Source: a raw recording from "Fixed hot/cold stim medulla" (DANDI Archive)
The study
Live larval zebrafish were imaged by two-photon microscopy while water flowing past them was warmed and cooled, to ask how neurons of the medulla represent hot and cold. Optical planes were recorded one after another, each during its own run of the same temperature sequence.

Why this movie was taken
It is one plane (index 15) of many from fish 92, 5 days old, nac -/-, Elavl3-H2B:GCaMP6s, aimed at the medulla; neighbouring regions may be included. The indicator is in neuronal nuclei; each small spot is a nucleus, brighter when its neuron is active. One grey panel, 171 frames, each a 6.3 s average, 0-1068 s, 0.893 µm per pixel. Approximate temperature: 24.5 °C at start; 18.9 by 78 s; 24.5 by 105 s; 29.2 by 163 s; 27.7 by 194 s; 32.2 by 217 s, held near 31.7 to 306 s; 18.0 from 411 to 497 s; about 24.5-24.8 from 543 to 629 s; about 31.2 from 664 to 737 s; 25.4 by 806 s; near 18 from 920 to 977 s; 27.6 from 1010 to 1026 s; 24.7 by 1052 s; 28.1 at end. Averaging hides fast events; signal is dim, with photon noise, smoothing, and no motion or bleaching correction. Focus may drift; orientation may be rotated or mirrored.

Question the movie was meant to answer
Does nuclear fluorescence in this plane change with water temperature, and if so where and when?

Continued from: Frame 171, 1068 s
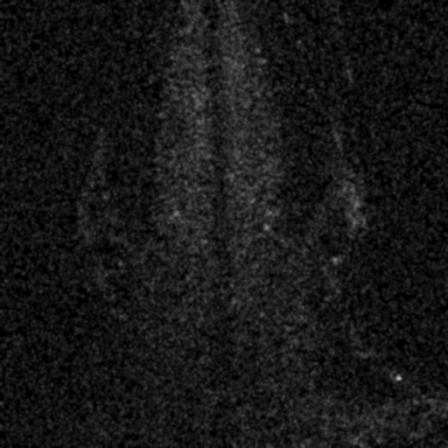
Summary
Neurons on both sides of the midline respond most strongly and repeatably when the water becomes cold. Skin thermosensory neurons probably drive them through hindbrain relays, and sustained firing should raise nuclear calcium, which H2B:GCaMP6s reports slowly. From a sparse baseline at 0 s, the medial columns, lateral bands and diverging groups brighten near 20-22 °C in all three coolings, peaking at 75, 421 and 936 s; the second peak is the largest, about fivefold above the starting level. The ramps fell at similar rates but began near 24 or 31 °C, so the shared onset temperature favours a cold threshold. Most activity fades during both long holds near 18 °C, probably because the input adapts, with late narrow-end rises at 490-496 and 961-974 s, then falls toward baseline on warming. The brightest transverse-row cells and one mid-column nucleus stay lit through the holds and fade on warming. Heat near 29-32 °C brings weaker, patchier activity at 207-232 s and 653-685 s, favouring one column and then the other, while water below about 29 °C recruits few lasting cells. Throughout, the tissue slides by up to about 6 µm with water temperature, which alters the nuclei in view.

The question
Partly. Nuclear fluorescence changes with temperature, most clearly in cold. Neurons of both medial columns, the lateral bands and the diverging groups are near baseline at 0 s, bright at 396 s, fading but still raised at 440 s, and dim again at 1068 s. Matching rises in three coolings, also seen in other planes of this fish and in two other fish, make coincidence or bleaching poor explanations. The size of the rise and unequal changes among neighbours argue against a uniform thermal effect on the indicator. Heat responses are unresolved: arc cells appear when heat displaces the tissue, and another plane of this fish shows visibly different anatomy in heat. Cold sensing, cold-evoked swimming and arousal cannot be separated without behaviour, and single-cell tuning needs motion-corrected traces, in which axial displacement must also be controlled.

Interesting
1. Neurons in the narrow-end half of both columns brighten late in both long cold holds (490-496 and 961-974 s), after most others have faded. They may form a delayed cold or swim-related population. Confidence is low to moderate, since a repeated tilt would look similar and other planes show no clear whole-plane match. Tail recording, volumetric imaging and holds of varied length would test this.

2. The transverse row strengthens during both coolings from heat while the water is still above 25 °C, dims once the second of these slows after 806 s, and stays bright through both cold holds. Its cells may respond to falling temperature as well as to cold. It is hidden during heating and faint in mild water, so focus could produce part of this pattern, and its brightest cells reach the display ceiling. I am confident the row recurs, but not of its cause. A calcium-independent nuclear label, and ramps of different rate to one end temperature, would separate these.

3. The cold response fades although the temperature is steady, here, in other planes of this fish and in a second fish. Confidence in the fade is high, but whether afferents or relays adapt is unknown. Imaging trigeminal neurons and medulla together during cold steps would show where adaptation begins.

